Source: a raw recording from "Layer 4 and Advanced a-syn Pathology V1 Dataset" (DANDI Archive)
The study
Alpha-synuclein preformed fibrils, which seed Lewy-like aggregates, were injected into mouse primary visual cortex (V1). Neuronal calcium was then imaged in vivo, in layer 4 at 3-6 months and in Thy1-jRGECO1a mice at an advanced stage, 11-13 months.

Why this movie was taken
It is a spontaneous activity run in live Thy1-jRGECO1a mouse 1181, 13 months after injection; the file does not say whether this mouse got fibrils or was a control. Two-photon imaging of jRGECO1a, a red calcium indicator in excitatory neurons that brightens when they fire; it does not label aggregates. Left: fluorescence, fixed contrast. Right: same field, rise above each pixel's 30th percentile in the clip (dF/F), black 0% to white +24%; fine speckle is noise and embossed edges are tissue motion. The clip covers 0 to 59.6 s in 150 frames, about 0.4 s apart, from raw frames 489-1088 of 3005, four averaged per frame, so fast events are blurred. Frames were rigidly aligned (largest shift 4 px) and smoothed in time and space; bleaching was not corrected. Scale not recorded; the picture may be rotated or mirrored.

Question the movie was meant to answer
What spontaneous calcium activity, if any, occurs in this field of V1 during the minute, where and when?

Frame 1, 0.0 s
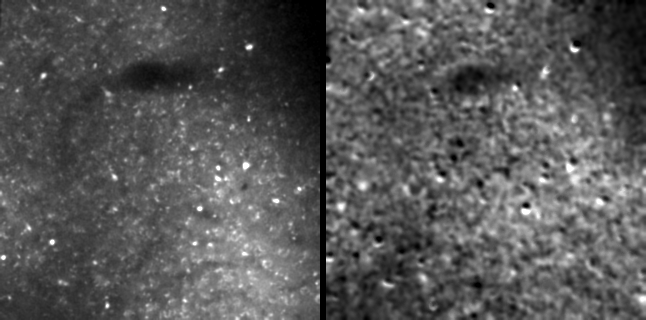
This field is living primary visual cortex, where Thy1-driven jRGECO1a sits in a subset of excitatory neurons. When such a cell fires, voltage-gated channels admit calcium, the indicator brightens within tens of milliseconds, and it dims over the following second or so as calcium is pumped out (in mouse V1 it half-decays in about 0.4 s; PMC4846379). Axons and dendrites too fine to separate add a shared neuropil glow, which follows the summed activity of many cells. In other studies, alpha-synuclein fibrils seed aggregates that disturb synapses (PMC5412764) and raise spontaneous firing (PMC8643497); this run asks what activity arises without stimulation at 13 months, in a mouse whose treatment is unstated.

At the start, the tissue offers diffuse neuropil and scattered compact bright spots, with few recognisable cell bodies. The spots are probably indicator held in lysosomes, which is known for jRGECO1a in these Thy1 lines (PMC6181368), or age-related lipofuscin, or small processes; they cannot be read as aggregates. The elongated dark band is probably a blood vessel blocking light.

The neuropil sits about 11% above its baseline across the field. The vessel and the dim corner look lower only because dim places are damped in dF/F; their own fluorescence is raised as much. A shared calcium rise, unbleached indicator or a focus shift could all look like this. Paired dark-bright edges on the brightest spots show the tissue is displaced. A few spots on the side away from the brightest region lack a dark partner and could be firing, but one moment cannot show it.

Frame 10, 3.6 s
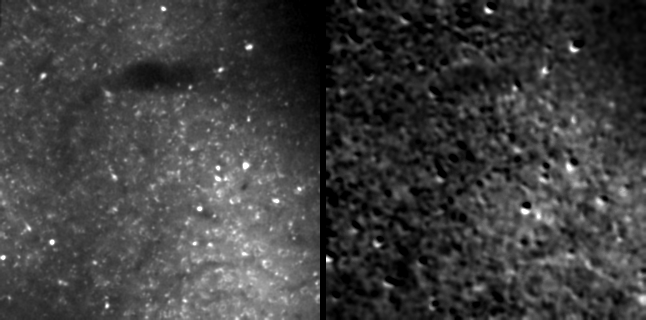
The excitatory network's shared signal rises and falls within seconds: the neuropil dims by 1.6 s, climbs at 2.8 s to a level above the starting one, then falls to its lowest so far by 3.6 s. That rebound rules out bleaching for the fast part of this change. Groups of axons and dendrites are probably raising and clearing calcium together, as in spontaneous cortical activity elsewhere, although small focus shifts could contribute. The drop is uneven: tissue beside and beyond the vessel loses about 8 to 9 points, while the brightest region loses about 5 and stays above baseline.

Against this background, spots lit at the start on the side away from the brightest region are gone by 0.8 s, which fits brief firing. Three small sites in the tissue farthest from the vessel then brighten separately. One is up at 0.8 s and weaker at 1.2 s, a second appears at 1.6 s, and a third at 2.8 to 3.2 s. Their compact shape without paired dark edges fits brief calcium entry, probably in single cell bodies or processes. All are gone by 3.6 s, so firing there looks sparse and not synchronised.

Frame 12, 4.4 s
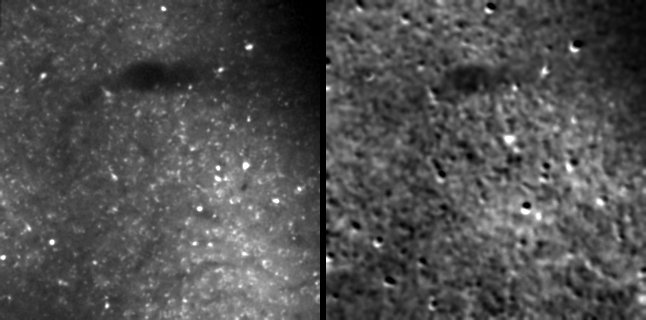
The network's shared calcium signal climbs again, most of it between 4.0 and 4.4 s. Neuropil alongside and beyond the vessel, which had quieted most, now recovers most, while tissue at the edge farthest from the vessel lags and the brightest region, already raised, changes least. A simple gain in illumination would lift the brightest region in proportion to its fluorescence; its small change therefore points to a source in the neuropil. Many axons and dendrites probably took up calcium together as local and long-range inputs became active. The displacement edges stay the same through the rise, so sideways movement explains little of it, though a focus shift remains possible.

One compact site between the vessel and the brightest region brightens sharply at 4.4 s, having been inconspicuous at 4.0 s. It stands about 14% above its surroundings without a matching dark edge, so it is probably calcium entry into one small soma or process during firing. Its decay has yet to be seen.

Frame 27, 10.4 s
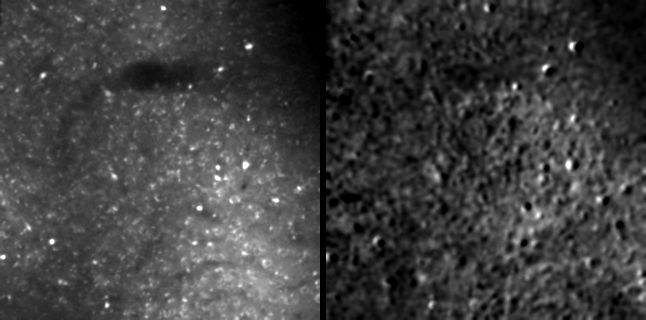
The excitatory network's shared calcium signal pulses twice more and then drains away: after a dip at 5.6 s the neuropil is slightly raised at 6.0 to 6.4 s, dips at 6.8 s, rises more clearly at 7.6 s, and declines to a darker, patchier state by 10.4 s. Tissue on the side away from the brightest region and beyond the vessel quiets most. Fewer axons and dendrites there are probably active by then. The tissue shifts between 4.8 and 5.2 s, reversing the displacement edges, but it is nearly still from 7.2 to 8.4 s, so movement explains little of the 7.6 s pulse.

The compact site that flared at 4.4 s is gone by 5.6 s, which supports a brief firing event. During the weak first pulse, a site beside the vessel lights up at 6.0 s, and three small sites in the dimmer tissue stand out at 6.4 s and fade by 7.2 s. The 7.6 s pulse brings at least three more, one of them up from 7.2 to 8.4 s and nearly gone at 9.6 s, when a close neighbour brightens, then weakens by 10.4 s. These look like single somata or processes firing at different times. Two events do not establish that one drove the other.

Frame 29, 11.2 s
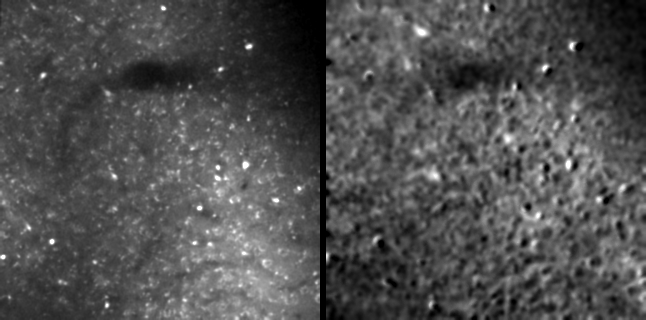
The excitatory network starts another shared calcium rise, this one led by tissue beyond the vessel. Neuropil there has climbed nearly two-thirds of the way by 10.8 s, when the side away from the brightest region has climbed about two-fifths; both rise further by 11.2 s, while the far corner of that side lags and the brightest region changes less. Displacement edges keep the same direction throughout and resting spots stay as sharp, so movement explains little of the rise. Many axons and dendrites are probably being recruited within about a second, although a small focus change is not excluded.

On top of this, one compact, slightly elongated site beyond the vessel appears at 10.8 s and is bright by 11.2 s without a dark partner, probably calcium entering one soma or process as it fires. A weaker neighbour nearer the vessel also rises. So does the site between the vessel and the brightest region that flared at 4.4 s, so the same cell or process is probably firing a second time. This time, local events coincide with the neuropil rise, which suggests shared input but does not prove it.

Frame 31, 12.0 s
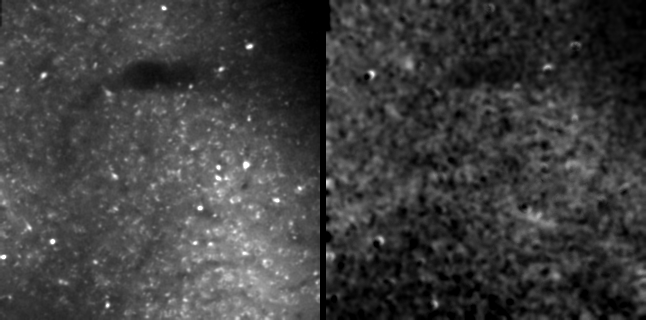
The excitatory network's shared calcium rise ends almost as fast as it began. Neuropil dims modestly by 11.6 s and drops steeply by 12.0 s, most deeply beyond and around the vessel and this time including the brightest region; tissue farthest from the vessel ends lowest on the side away from the brightest region, where the rise had been smallest. The first step occurs while displacement edges stay almost unchanged, so it probably reflects fewer axons and dendrites firing while calcium is pumped out and unbinds from the indicator. The second coincides with those edges turning to a new direction, so a tissue shift, perhaps with a focus change, may exaggerate it.

The local events end on different schedules. The elongated site beyond the vessel is already fading at 11.6 s and gone by 12.0 s, as is the site between the vessel and the brightest region. The neighbour nearer the vessel instead peaks at 11.6 s and lingers faintly, while another compact site farther from the vessel, lit once before at 10.0 s, stays bright at 11.6 s before fading. These staggered decays suggest separate somata or processes firing within one brief network episode, not one uniform brightness change.

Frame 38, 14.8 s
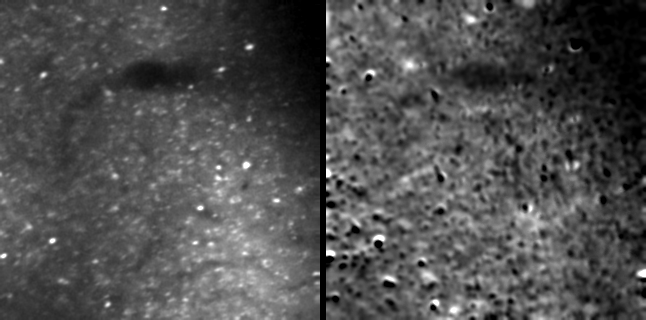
The excitatory network stays fairly quiet for about two seconds, then probably enters another shared calcium rise, mixed with tissue movement. On the side away from the brightest region and beyond the vessel, neuropil is still low at 13.6 s, begins recovering at 14.0 s and rises steeply through 14.4 and 14.8 s, by 7 to 9 points. The brightest region gains only about 2, and the dim corner falls. For the whole field this is no larger than the pulse near 4.8 s. Resting spots also smear and lose about a tenth of their contrast just as the neuropil rises, and the corner of tissue farthest from both the vessel and the brightest region shifts more than the rest. So tissue is moving within the averaged frames or tilting out of focus, and the size of the rise is uncertain. In other studies, body movement and arousal both shift the brain and recruit cortex; that may be happening here, but behaviour is not shown.

One compact site beyond the vessel is faintly up at 14.0 s, before the smearing, and bright by 14.4 s, so calcium entry during firing is likely. A second near the vessel's end brightens by 14.4 s, where one had lit at 11.6 s. A thin, straight process also emerges, either a dendrite or axon filling with calcium or one moving into focus.

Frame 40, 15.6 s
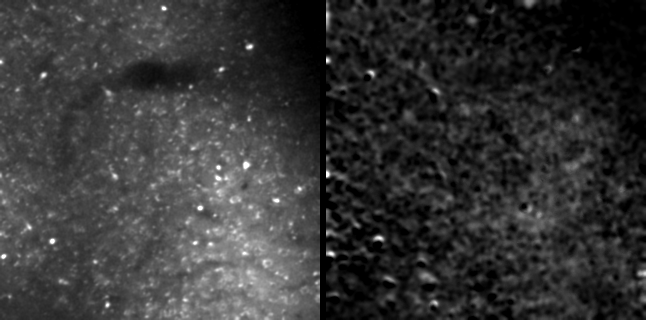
The mixed rise of calcium signal and movement now collapses, probably because firing eases and calcium is cleared while the tissue also returns toward focus. Neuropil dims moderately by 15.2 s, while displacement edges hardly change and spots are still smeared, which favours a real fall in calcium. It then drops steeply by 15.6 s, just as fine spots sharpen and many of their dark holes shrink. So much of that second step, and probably part of the preceding rise, may come from tissue movement. The side away from the brightest region and the tissue beyond the vessel lose about 8 points, the brightest region about half as much, so the decline is uneven and is largest where the rise was largest.

The compact site beyond the vessel weakens at 15.2 s and is gone by 15.6 s, as expected after brief firing. The straight process breaks up and disappears on the same schedule, so calcium clearance and loss of focus remain equally possible. Another thin line near the vessel's end becomes clearer as the neuropil falls; refocusing probably reveals it, so it is not evidence of new firing.

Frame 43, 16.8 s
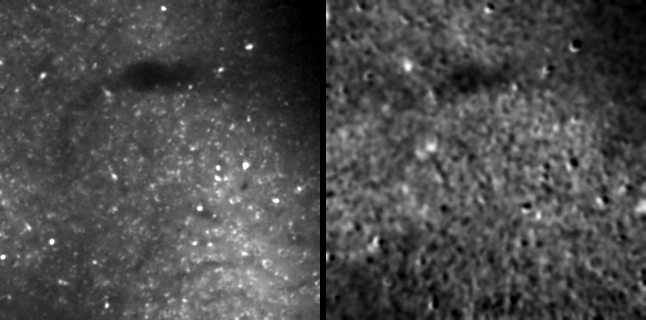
The excitatory network falls briefly to its quietest state so far, then enters the largest shared calcium rise of the minute up to now. By 16.0 s the neuropil is close to baseline, a little higher around the brightest region, and displacement edges have almost vanished while spots are sharp again. A low signal with the tissue well aligned suggests a real lull. Neuropil then recovers by 16.4 s and climbs to about 6 points above the lull by 16.8 s, 8 to 10 points beyond the vessel and on the side away from the brightest region, with the tissue edge farthest from the vessel rising least. Fine spots stay sharp and keep their contrast, unlike at 14.8 s, so neither smearing nor a gain in illumination explains it. Many axons and dendrites are probably active together, though returning displacement edges leave room for some focus change.

Two adjacent compact sites on the near side of the vessel, away from the brightest region, and another beyond its end are faint at 16.4 s and bright by 16.8 s. They probably mark calcium entry into firing somata or processes; the close pair could belong to one cell. The site beyond the vessel's end lies where flares appeared at 11.6 and 14.4 s, so one cell there is probably firing for the third time.

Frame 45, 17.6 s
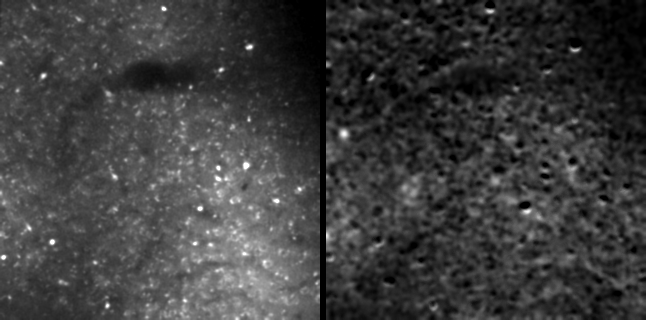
The excitatory network's shared calcium rise ends within about a second, like the earlier pulses, while one probable neuron or process starts firing as the rest quiet. Neuropil dims modestly by 17.2 s, with displacement edges largely unchanged, so reduced firing and calcium clearance probably account for that step. It drops steeply by 17.6 s, most around and beyond the vessel, but the edges turn to a new direction then, so a tissue or focus shift may deepen the fall.

The adjacent pair and the site beyond the vessel's end weaken together by 17.2 s and are gone by 17.6 s, as expected after brief firing. In contrast, a compact site at the field margin away from the brightest region appears at 17.2 s and stands out more at 17.6 s, without a dark partner. Calcium entry there probably outlasts the network pulse. A small bright spot near the former pair broadens into a dim, roughly soma-sized patch, which could be a firing cell or one moving into focus.

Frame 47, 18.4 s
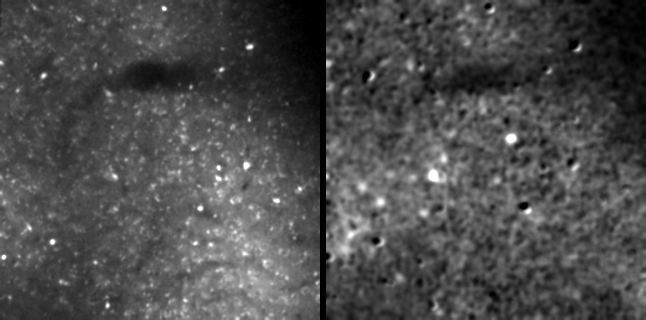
The excitatory network starts another shared calcium rise, this time with a cluster of local events. Neuropil on both sides of the vessel climbs together, a little over half of the way by 18.0 s and the rest by 18.4 s, most on the side away from the brightest region; the corner of that side farthest from the vessel is already at its peak by 18.0 s. Axons and dendrites are probably being recruited within the same second, with no clear spread across the field. Displacement edges rotate over the same interval, so a focus change may contribute.

The margin site fades by 18.0 s and is gone by 18.4 s, as expected when firing stops and calcium is cleared. The soma-sized patch also fails to persist, leaving its identity unresolved. The compact site between the vessel and the brightest region that flared at 4.4 and 11.2 s jumps up again by 18.0 s and stays bright without a dark partner, so one soma or process there is probably firing for the third time. Another intensifies by 18.4 s beside a resting bright spot, at the place lit at 10.0 and 11.6 s; at about 23% above its surroundings it is the strongest flare so far, too large and compact to be displacement alone. Several weaker spots nearby brighten as well, hinting at shared local input.

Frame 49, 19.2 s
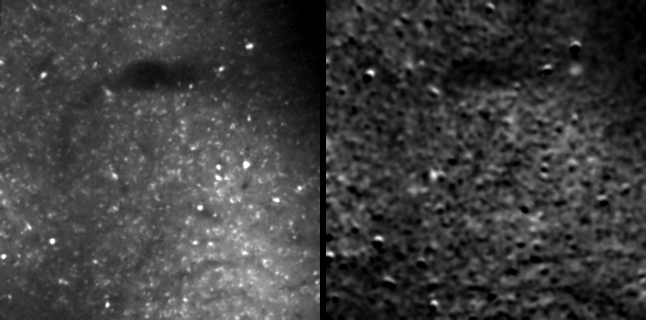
The excitatory network's shared calcium rise ends, and the local firing that came with it fades at different rates. Neuropil loses most of its signal by 18.8 s and a little more by 19.2 s, dropping furthest on the side away from the brightest region. Fewer axons and dendrites are probably active while calcium is cleared, but displacement edges keep rotating, so movement may deepen the fall.

The compact site between the vessel and the brightest region is much weaker by 18.8 s and gone by 19.2 s, and the weaker neighbours fade on a similar schedule, as expected after brief firing. The site beside the resting spot stays bright through 18.8 s and only then shrinks. Its persistence while edges rotate favours real calcium entry, perhaps from a longer burst, with displacement secondary.

Near the dim corner past the vessel's end, a soft round site emerges by 19.2 s without a dark partner. A soma or process there is probably starting to fire as the rest quiet.

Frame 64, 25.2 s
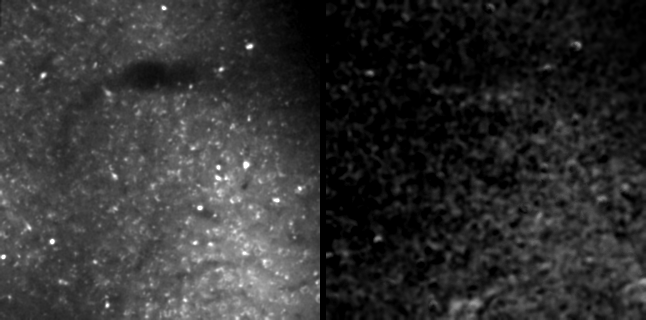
The excitatory network drifts through weaker, patchier activity and then into a lull that is deepest beyond the vessel and on the side away from the brightest region. Neuropil declines by 21.2 s, partly recovers by 22.4 s and becomes uneven by 24.0 s; these swings are only 1 to 2 points, well below the earlier pulses. By 25.2 s the quiet side is close to baseline, lower than before beyond the vessel, while the field as a whole is no lower than at 16.0 s. Displacement edges are now weak, so this probably reflects little firing and cleared calcium, with slow bleaching or a focus change adding to the fall. The brightest region stays modestly raised, so the quiet is not uniform.

The round site near the dim corner fades by 20.0 s and is gone by 21.2 s, as expected after brief firing. A compact site beyond the vessel, at the place lit at 14.4 s, flares at 20.4 s. Two compact sites away from the brightest region at 22.4 s, and another closer to it at 23.2 s, probably mark separate sparse events; each is soon gone. By 25.2 s, two broader, soft patches appear at the margins of the brightest region. They could be clustered processes or somata taking up calcium, or structures entering focus; their persistence will help decide.

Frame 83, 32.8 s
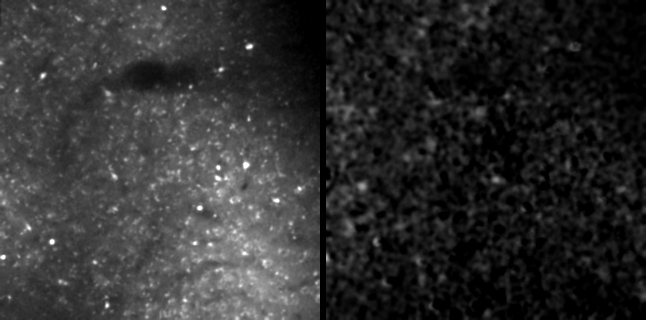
The excitatory network stays in weak activity, and its spatial balance shifts. Neuropil recovers modestly by 26.0 s. By 27.2 s the tissue beyond the vessel lights up on its own, with several compact sites there glowing together, while the signal falls elsewhere; a local group of cells and processes is probably active without the rest of the field. By 27.6 s that patch fades too, and the lull is deepest in the brightest region and the tissue beside it. Partial recovery there by 28.8 s rules out bleaching alone for that dip, so fewer axons and dendrites were probably firing, with focus change possible. A broader rise of about 2 points peaks near 32.0 s, strongest on the side away from the brightest region, at about 5. By 32.8 s the brightest region is again low, while tissue away from it and beyond the vessel is slightly raised. The brightest region's earlier persistent elevation may therefore partly reflect slow bleaching or focus drift, not sustained firing.

The two soft marginal patches fade by 26.4 s; one small spot beside them brightens at 26.8 to 27.2 s and is gone by 27.6 s, which fits transient calcium entry or loss of focus. A compact site on the vessel's near side is bright at 28.8 s, where one had lit at 7.6 s, and absent by 30.4 s, probably one soma or process firing again. Two separate sites, one away from the brightest region and one between it and the vessel, appear by 32.8 s. Firing looks sparse.

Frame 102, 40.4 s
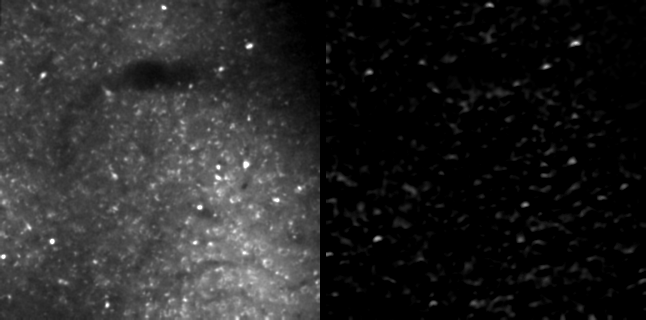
The excitatory network swings between lulls and shared calcium rises about 2.4 s apart, near 34.4, 36.8 and 39.2 s. The first two are weak, 1 to 2 points; the third climbs more than 4 points from a trough at 37.6 s, as much as most early pulses, and looks faint only because the slow fall in signal has lowered the level it starts from. Between the first two, at 35.2 s, neuropil away from the brightest region drops to baseline while that region stays modestly raised. Groups of axons and dendrites are probably intermittently recruited. Displacement edges are alike at 38.0 and 39.2 s, supporting real calcium entry in the third rise; they have reversed by 40.4 s, so movement may deepen the fall that follows.

Both sites seen at 32.8 s are gone by 34.0 s. Soft sites at the brightest region's margin light up by 36.8 s and vanish by 38.0 s. During the 39.2 s rise, two compact sites, one near the vessel and one at the field margin, probably mark firing somata or processes. The vessel-side one lies where a site lit at 6.0 s and a fainter patch at 32.8 s, so perhaps one cell is firing repeatedly. The persistent spot nearby is a displaced resting spot.

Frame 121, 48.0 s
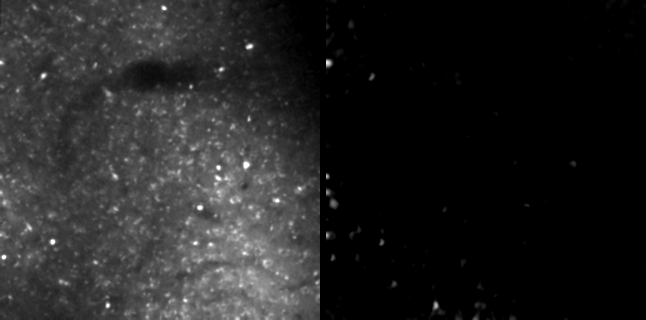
The excitatory network passes through four shared calcium rises about 2 s apart, near 41.2, 43.2, 45.6 and 47.2 s, then falls into a lull that takes in almost the whole field. The first gathers mainly on the vessel's near side, away from the brightest region, and has drained by 42.0 s. The second is broader and the strongest of the four, about 3.5 points overall and 8 on the side away from the brightest region, with the brightest region joining in, so axons and dendrites are probably being recruited widely. It fades first in the brightest region, lingering on the opposite side at 44.0 s. In the rise at 45.6 s this pattern reverses, with the brightest region gaining most, which fits changing local input better than bleaching, though tilt or focus shifts could mimic it. The rise at 47.2 s is again larger on the opposite side.

A compact site beside the vessel lights up at 41.2 to 41.6 s and is gone by 42.8 s; it lies where one flared at 39.2 s, so one cell is probably firing again. Softer sites nearby, and single ones at 43.2, 44.0 and 45.6 s, are equally brief.

By 48.0 s even the brightest region is below baseline, having lost about 3 points in 0.8 s. That is too fast for bleaching, which only lowers the level slowly, so firing is probably sparse, with defocus possible; most remaining marginal crescents look like displaced resting spots.

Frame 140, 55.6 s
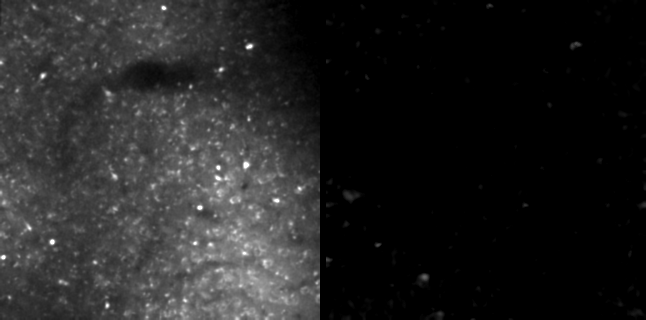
The excitatory network makes three more broad calcium rises, near 49.2, 51.6 and 53.6 s, each of 3 to 5 points and as large as most early ones, before another field-wide lull. At 49.2 s the neuropil recovers from the lull, most on the side away from the brightest region; the signal is nearly gone by 50.4 s, returns at 51.6 s and is gone again by 52.4 s. The brightest region joins the first two fully, gaining 4 to 5 points from its own troughs, so it is not silent, although the slow fall in signal now keeps it near baseline. The rise at 53.6 s gathers between the vessel and the brightest region and toward the opposite side, then gives way to patches beyond the vessel and toward the far margins at 54.4 s. Many axons and dendrites are probably recruited together each time, with local inputs changing, though tilt or focus could mimic the shifts in place.

At 53.6 s the site between the vessel and the brightest region flares to about 16% above its surroundings, where flares occurred at 4.4, 11.2 and 18.0 s, so one cell or process there is probably recurrently active. A site at the margin on the side away from the brightest region, lit at 17.6 s, also flares again at 49.2 s.

Two soft sites stand out in the final lull, and each had lit before: one at 49.2 s, the other, nearer the field margin, at 52.0 s. Both went dark in between, so each is probably a soma or process firing again, this time without a neuropil rise.

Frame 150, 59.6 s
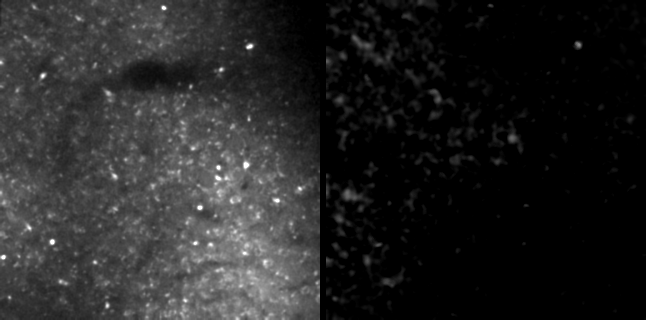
The excitatory network makes two more shared calcium rises, the second more local. Neuropil lifts about 2.5 points by 56.8 s, most beyond the vessel and on the side away from the brightest region, and is gone by 57.6 s. A compact site at the field margin, lit at 56.8 s, stays bright through that lull, so a soma or process there probably keeps firing after the network quiets.

One of the two soft sites from the last lull also goes dark, then returns by 58.4 s and is brightest at 58.8 s within a dense neuropil patch on the side away from the brightest region, which gains about 5 points. By 59.6 s this patch fades as tissue beyond and below the vessel brightens, and the recurrent site between the vessel and the brightest region glows weakly again. Clustered local input probably shifts, though tilt could contribute; the repeated flares suggest a few recurrently active cells, not necessarily the source of the rises.

The brightest region joins both rises only weakly, by about 1 point each, and stays below baseline because the slow fall in signal has lowered it. Its dark appearance therefore cannot be read as silence.

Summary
Excitatory neurons in this cortex carry jRGECO1a, which brightens as firing admits calcium and dims as calcium is cleared. Axons and dendrites too fine to separate give a shared neuropil signal, while compact sites are probably single somata or processes. The neuropil rose and fell throughout the minute, usually for a second or two. In the first 20 s it peaked near 2.8, 4.8, 7.6, 11.2, 14.8, 16.8 and 18.4 s. The rise to 16.8 s was the largest, about 6 points of dF/F over the whole field, and followed a well-aligned lull at 16.0 s; the one at 14.8 s came with tissue movement. From about 20 to 37 s activity was weaker and patchier, with rises of 1 to 2 points. Pulses then returned about every 2 to 3 s, near 39.2, 41.2, 43.2, 45.6, 47.2, 49.2, 51.6, 53.6, 56.8 and 58.8 s, at 2.5 to 4.6 points, as large as most early ones. Compact sites flared during pulses and outside them (17.6 s), usually for a second or less. Beneath this the signal sank by about 10%, in every part of the field including the vessel and the dim corner. That is more likely bleaching or focus drift than quieting, and it hides the late pulses in the dF/F view.

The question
The movie answers it partly. Spontaneous activity probably occurs as brief, shared neuropil rises plus sparse, compact flares. The rises are widespread but uneven, usually strongest beyond the vessel and away from the brightest region, which often gains only a third to a half as much but does take part. They do not follow the size, direction or speed of tissue displacement, and resting spots keep their contrast through them, so sideways movement or a change in illumination cannot account for most. The 14.8 s rise is the exception, because spots lose about a tenth of their contrast. The best evidence is 10.4–12.0 s, when tissue beyond the vessel leads a rise with little displacement, and 16.0–17.6 s, when a large pulse ends while a site at the field margin stays lit. Small focus shifts and few recognisable somata still prevent counting active cells or comparing rates. With treatment unstated, nothing here can be attributed to fibrils.

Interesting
First, pulses often recur every 2–3 s, though not strictly rhythmically. They could reflect cortical state or arousal, or rhythmic movement with a focus component. A run from another mouse shows similar pulses, whereas another run from this mouse shows much smaller and slower ones, so they may depend on state and not on the animal. I am moderately sure they are largely neural. Recording locomotion, pupil and local field potential alongside a calcium-insensitive fluorophore would separate these.

Second, some sites are recurrently active. One between the vessel and the brightest region flared at 4.4–4.8, 11.2, 18.0–18.4 and 53.6 s, up to 18% above its surroundings, and weakly near 59 s; one near the vessel's end flared at 11.6, 14.8 and 16.8 s. Others fire out of step with the neuropil (17.6 s, 57.6 s). These could be a few cells with input or excitability unlike their neighbours'. Confidence is good that the first place recurs, low to moderate that it is one cell. Motion-corrected traces of the full recording, with z-stacks to identify somata, would test it.

Third, compact spots stay bright throughout, while recognisable cell bodies are few. Lysosomal indicator, known for jRGECO1a in Thy1 lines (PMC6181368), or age-related lipofuscin is likely, and the imaging plane may simply hold few labelled somata; cell loss cannot be inferred. Confidence in each origin is low. Spectral imaging, lysosome and neuron staining, and unlabelled age-matched mice would help.

